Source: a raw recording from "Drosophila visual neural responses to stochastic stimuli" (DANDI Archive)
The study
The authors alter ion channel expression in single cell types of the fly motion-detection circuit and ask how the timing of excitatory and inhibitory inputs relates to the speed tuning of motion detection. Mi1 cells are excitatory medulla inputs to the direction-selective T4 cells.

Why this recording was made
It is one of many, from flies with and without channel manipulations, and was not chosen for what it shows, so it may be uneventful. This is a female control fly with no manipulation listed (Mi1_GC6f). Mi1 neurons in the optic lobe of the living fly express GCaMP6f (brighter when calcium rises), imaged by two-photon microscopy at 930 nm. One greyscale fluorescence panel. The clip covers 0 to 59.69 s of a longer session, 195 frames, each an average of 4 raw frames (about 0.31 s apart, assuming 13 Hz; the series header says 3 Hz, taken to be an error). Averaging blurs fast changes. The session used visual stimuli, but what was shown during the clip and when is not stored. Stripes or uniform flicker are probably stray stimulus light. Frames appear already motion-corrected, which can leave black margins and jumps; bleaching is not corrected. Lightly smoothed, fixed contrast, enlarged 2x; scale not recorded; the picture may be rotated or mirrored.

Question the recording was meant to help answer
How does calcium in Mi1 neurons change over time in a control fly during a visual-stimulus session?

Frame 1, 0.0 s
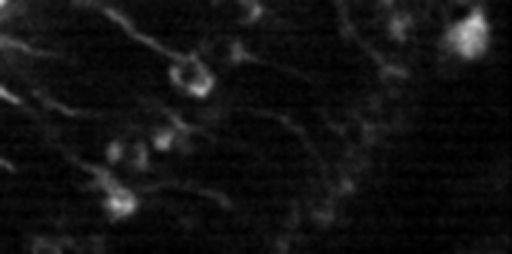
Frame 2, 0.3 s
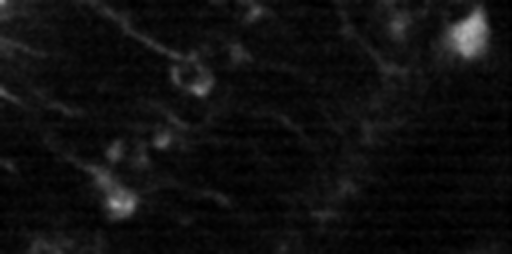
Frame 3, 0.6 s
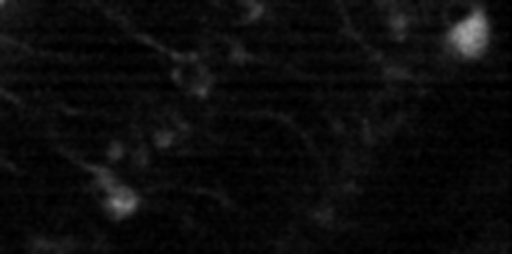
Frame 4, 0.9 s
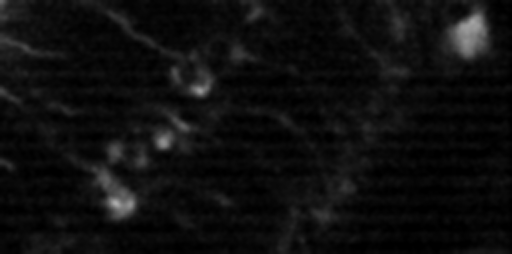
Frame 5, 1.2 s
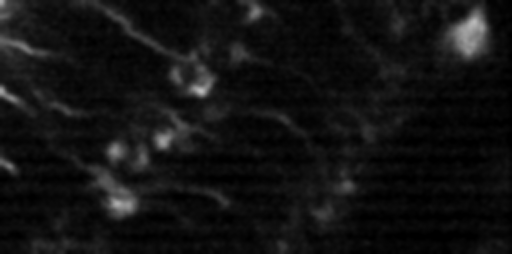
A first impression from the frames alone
Faint background stripes seem to come and go about every 10 s and might recover the missing stimulus timing. In the sampled frames, regular horizontal stripes are visible near 0-1.5, 10-11.7, 20-24, 30.5-34, 41-44, 51-54.5 and again at 59.7 s. They are weak or absent near 5-8, 15-18.5, 25.5-27, 39, 46-49 and 56-58 s. The background says stripes are probably stray stimulus light, so an on-off stripe cycle near 10 s would be a stimulus clock inside the data. Several calcium-like events fall 2-3 s after a stripe epoch begins (cluster at 12.6, 41.8 and 52.9 s; soma near the large body at 22.5 and 43 s). That is suggestive only: the contact sheets sample few frames and stripes show better in dim frames.

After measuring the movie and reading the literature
Stray projector light reveals hidden stimulus timing
Faint background stripes switch on for 5 s and off for 5 s in this recording and in three of five others, most likely because stimulus-projector light leaks into the microscope; this gives back a missing stimulus clock, but calcium events in this fly were not shown to follow it.

Three tests this claim needs could not be run: comparison with the stimulus log, a projector-off control, and unaveraged frames. What follows is what the pixels support.

The fly was watching a projected stimulus whose timing is not stored. The first reader suspected that faint background stripes return about every 10 s. They do: stripe power is a square wave of 10.0 s, half on and half off, 4.65 times stronger on, at equal background level. Every time the reader listed falls on the correct side. The cycle is present in 4 of 4 mid- or late-session movies and 0 of 2 clips from session starts. In 3 of 3 equal-length sessions it keeps one clock from the first frame (p=0.0016); the main session, of another length, does not fit that clock.

Leaked projector light is the best explanation. The spacing is near 180 Hz if the frame rate is 13 Hz and the frame has 127-128 lines, and a paper with overlapping methods uses 180 Hz projectors with 5-s uniform interleaves. It also says its filters stopped such leakage. The background is steadier during stripes in 20 of 22 cycles, suggesting that stripes mark uniform light and the gaps the fluctuating stimulus; one movie, at 3 of 5, does not support this. In 15982871 the stripes do not return after the last epoch and the background level falls several seconds later, near the session's end, as expected if stimulation stopped, though the two do not coincide.

That calcium events follow stripe onset is not established in the main fly. In the reader's regions four of five rises fall 1.1-1.5 s after onset, but three tests without selection find nothing (p=0.68, 0.75, 0.36). One of these detects locking in two other flies, with opposite signs; the onset test is weaker and misses one of them. Pooled, the seven largest events in three flies all begin 0.1-3.2 s after onset, but the size cut was chosen afterwards and a looser cut gives p=0.07. This is a lead for a pre-set test in control flies.

An earlier thought, that the 0.9 Hz rhythm is endogenous because it persists in steady light, is withdrawn: it is coherent with the background and with image movement.

Averaging four frames could weaken the stripes but would not give their sharp 5-s edges together with alternating background flicker; raw frames would settle it. The stripes are thus an imaging artefact with a use: they may restore stimulus epochs to recordings that lost them. They say nothing by themselves about Mi1 biology.

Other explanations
(1) Detector or electrical noise: the switching and session lock speak against it; about 5%, since no projector-off control exists.
(2) Visible only in dim frames: refuted, 7.7 vs 0.95 relative power at equal mean background; <1%.
(3) Stripes mark the main stimulus and the gaps the interleave, or both are stimuli: about 25%; background fluctuates more in the gaps in 20 of 22 cycles, but 15983140 is only 3 of 5.
(4) Averaging beat: about 2%; sharp edges; needs raw frames.
(5) Calcium events in the main fly follow stripe onset: about 25%; selected regions for, three unselected tests against. The consistency test can detect locking: none of 300 shuffles reached it in 15982734 (r=0.23) and 15982871 (r=0.43). The onset test has weaker power: it misses 15982734 (p=0.79).

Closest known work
PMC10522332 (opened), the nearest: 180 Hz DLP projectors, 5-s uniform interleaves, 930 nm, 6-13 Hz imaging. It studies turning and T4/T5/HS/CH cells, reports no stripes and says filters prevented leakage. Left as new: only that a leak in these files carries a 10-s clock.
PMC7515906 (passages): fly two-photon imaging with a projector; bleed-through is filtered out, not used as a clock.
PMC10082110 (passages): DLP projectors carry 60, 120 and ~480 Hz components; no microscopy.
PMC4299654 (abstract opening only): toolbox for stimulus-aligned two-photon analysis.

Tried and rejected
Stripe phase as a finer clock: not coherent. Frozen light sequence in the gaps: pairwise r -0.42 to 0.39. One clock for four sessions: fails. The 0.9 Hz Mi1 rhythm as an endogenous rhythm under steady light: withdrawn. It is larger in stripe epochs in 6 of 6 cycles (ratio 1.31; shifted-clock maximum 1.42; 15982734 shows 0.50), but it is coherent with the background signal (0.65, null 95% 0.35) and with sideways image shift (0.37, null 0.32), so light, scattered fluorescence and movement are not excluded; aliasing from 3.25 Hz sampling is also open. Movement behind state differences: mean shifts up to 0.04 px in main, 0.2 px in 15982734, 0.3-0.7 px in 15982871, so not excluded in the last. 15982871 was cut at frame 168 in the clock-lock and calcium tests after its ending was seen; uncut its onset test gives p=0.009.

